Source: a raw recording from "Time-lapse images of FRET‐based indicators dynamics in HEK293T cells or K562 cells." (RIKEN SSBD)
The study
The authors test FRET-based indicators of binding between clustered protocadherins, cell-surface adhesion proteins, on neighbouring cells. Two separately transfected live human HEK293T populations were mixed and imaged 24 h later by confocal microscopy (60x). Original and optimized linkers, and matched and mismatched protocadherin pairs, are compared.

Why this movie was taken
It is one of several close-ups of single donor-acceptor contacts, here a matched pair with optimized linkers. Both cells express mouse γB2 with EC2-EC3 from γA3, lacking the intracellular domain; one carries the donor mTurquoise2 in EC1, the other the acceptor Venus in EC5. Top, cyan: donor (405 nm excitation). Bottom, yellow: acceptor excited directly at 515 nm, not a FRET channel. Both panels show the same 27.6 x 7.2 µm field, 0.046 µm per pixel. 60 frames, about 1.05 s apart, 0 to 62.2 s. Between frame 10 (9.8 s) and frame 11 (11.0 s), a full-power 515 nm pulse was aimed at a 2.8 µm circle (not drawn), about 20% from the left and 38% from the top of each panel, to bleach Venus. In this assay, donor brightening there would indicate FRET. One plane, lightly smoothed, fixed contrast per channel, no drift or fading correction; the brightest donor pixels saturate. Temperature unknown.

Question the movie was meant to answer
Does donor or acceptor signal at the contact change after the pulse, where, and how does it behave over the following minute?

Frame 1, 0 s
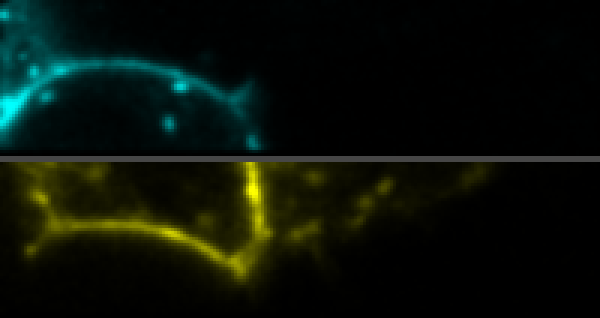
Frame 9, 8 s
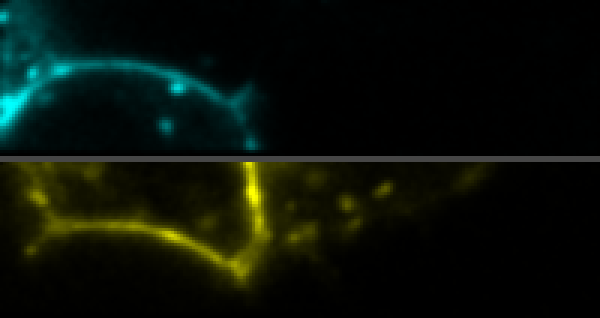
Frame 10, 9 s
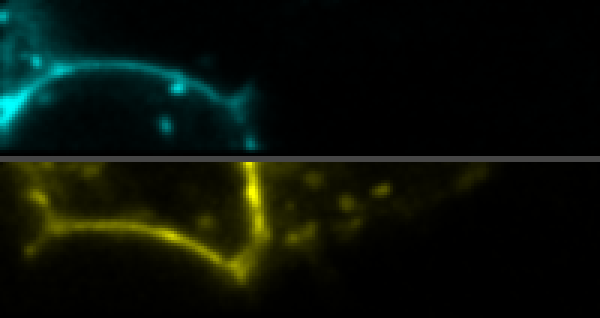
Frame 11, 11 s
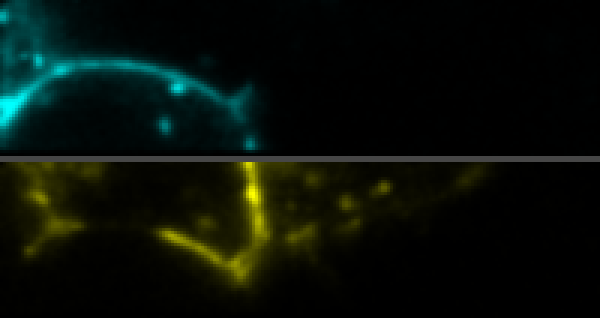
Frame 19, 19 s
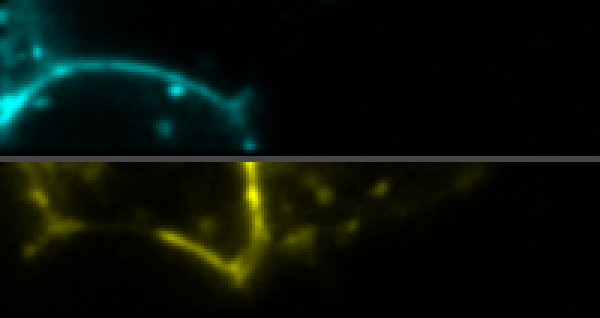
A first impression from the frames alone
One acceptor-cell punctum seems to carry a faint donor-channel signal as well, and both move together. Seen: a very faint donor-channel spot lies outside the arc, in acceptor-cell territory, at nearly the same field position as the Venus punctum the notes follow by its changes in sharpness. By eye both shift about half a micrometre toward the donor cell over the minute and keep their distance from the junction. Simple bleed-through looks unlikely, because the far brighter Venus border gives no obvious donor-channel signal. Inference: this could be a finger of the contact cut in cross-section, with both membranes reaching into the acceptor cell, or an endosome holding donor protein pulled across with its partner (trans-endocytosis). An autofluorescent lysosome excited at 405 nm is the main dull rival. It is the only candidate here for material from both cells within one structure off the contact line.

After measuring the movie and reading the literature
One spot carries both cells' colours, moving together
In one movie, one small spot on the acceptor cell's side of a contact glows in both colour channels and jiggles alike in both, so it is probably a single structure, but whether it holds protein from the neighbouring cell, is a cut through a contact fold, or is a naturally fluorescent lysosome cannot be decided here.

The test that would decide the biology, acceptor-only cells imaged at 405 nm, is not in this dataset, and neither are a z-stack or a spectrum. FRET at the spot was not tested because it lay outside the bleach circle. What follows rests on one spot in one movie.

Two cell populations each display one half of a protocadherin FRET pair. The reader saw a faint donor-channel spot on the acceptor side, over a Venus spot. It is there: above its brighter flank in 57 of 60 frames, in every averaged block, and with fitted amplitude 16 where the same fit along the arc gives 0-0.5. It is not Venus leaking across: the saturated Venus border gives donor 0.8 units without local contrast.

The two signals do move together, but the half-micrometre shift (0.55 and 0.54 µm) is largely shared with the surrounding cell. Better evidence is small independent jitter: r=0.81 in x and 0.63 in y, above all circular shifts (0.34, 0.36), not shared by arc, border or two other spots, and confirmed in x by a model-free centroid (0.75). Weaker are the frame-to-frame y differences (0.28), and brightness fluctuations do not correlate (0.01). I conclude it is probably one body carrying both signals.

What it is remains open. A vesicle holding donor protein taken up with its partner (about 35%) fits the free motion, the lack of a visible stalk, and slow donor fading, 8±5%/min against roughly 6% for the contact region. Such cross-over vesicles are documented for claudins with nearly the same fluorophores (PMC5557494) and for VE-cadherin (PMC3946293). A flexible contact finger cut across (about 28%) is almost as good, though its donor-to-Venus ratio is lower than the nearby arc's. An autofluorescent lysosome holding Venus (about 28%) is equally serious: donor-band spots with no Venus occur here and in 190330_02, and a distant Venus spot carries weak donor-band signal. Smoothing, enlargement and averaging could not make the spot, but a single plane can make a fold look like one.

No convincing match was found in 0 of 5 other movies by an automatic search that finds this spot in 6 of 6 blocks. The source paper reports contact FRET and, in the text searched, no such puncta. I found no report of protocadherin cross-over uptake. If real it would be a new member of a known class. For now it is a lead worth a control, not a finding.

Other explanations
1. Finger or fold of the contact in cross-section (about 28%). For: both labels, follows the contact broadly (separation 9.1-10.9 px). Against: jitter does not follow the arc; donor/Venus about 0.45 against 0.7-0.9 at nearby arc. A thin flexible finger could still fit; one plane only.
2. 405-excited autofluorescent lysosome or debris also holding Venus (about 28%). For: donor-band spots with no Venus exist, e.g. 190330_02 (amplitude 9.3, similar estimated gain) and the Venus-free right of this field (about 2); the Venus spot at x127,y8, far from the donor contact, has weak donor-band signal (contrast 0.3-0.8 against 1.6-4.3), though its jitter is not clearly shared (r -0.10/0.40, 3-frame bins). Against: this spot is brighter and the 190330_02 spot lost about half its amplitude while this one did not (focus may explain that).
3. Donor-cell fragment or shed vesicle on or in the acceptor cell (a few percent, overlapping the lead).
4. Chance overlap of two bodies (about 4%): shared jitter argues against it.
5. Bleed-through, fit artefact, noise (under 2%): checks.
6. Processing: display smoothing (0.8 px), enlargement, 8-bit scaling and cropping cannot put a spot in one channel from the other, nor give jitter its neighbours lack. My averaging did not create it: it is in single frames. A single plane can, however, make a contact fold look like a separate spot, which is rival 1.

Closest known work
PMC5557494 (passages read): nearest. mTurquoise2- and YFP-claudins in separately transfected, co-cultured MDCK-II cells give dual-colour, double-membrane cross-over vesicles, usually with both labels, ending in lysosomes. Same: mTurquoise2 plus a yellow protein, two-population design, dual-label spots. Differs: tight-junction protein, MDCK-II cells, identity proved by STED and inhibitors. Left as new, only if the spot is such a vesicle: the protein family (clustered protocadherin), without its intracellular domain.
PMC3946293 (passages read): VE-cadherin trans-endocytosis, Rac1/actomyosin dependent; a classical cadherin, internalisation proved by permeabilised staining.
PMC10544333 (passages read) and PMC4660814 (passages read): protocadherin-γA3 goes to endosomes/lysosomes through its cytoplasmic domain; no partner transfer in the passages read.
PMC5836524 (abstract only): EphB-ephrinB trans-endocytosis, another system.
PMC8593154 (source, opened): contact-site FRET only.

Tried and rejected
- Intensity-fluctuation correlation: none (r=0.01 detrended; 0.35 raw). Counts against the reader's own test.
- Frame-to-frame y differences: only r=0.28.
- Whole-field jitter as cause: rejected, border, arc and other spots do not share it.
- Arc-gradient fit artefact: rejected by null fits and a model-free centroid.
- Directed half-micrometre travel toward the donor cell: rejected, largely shared motion.
- Other dual spots: 190330_04, donor membrane, no shared jitter; 190417_07, one marginal block; main x98,y14, found in 3 of 6 blocks but mean offset -1.66 px and no shared jitter; main x127,y8, in 1 of 6 blocks, jitter unclear.
- Stalk: none visible in averaged normal profiles, limited by arc glow.
- Autofluorescence literature: no useful HEK293 reference.

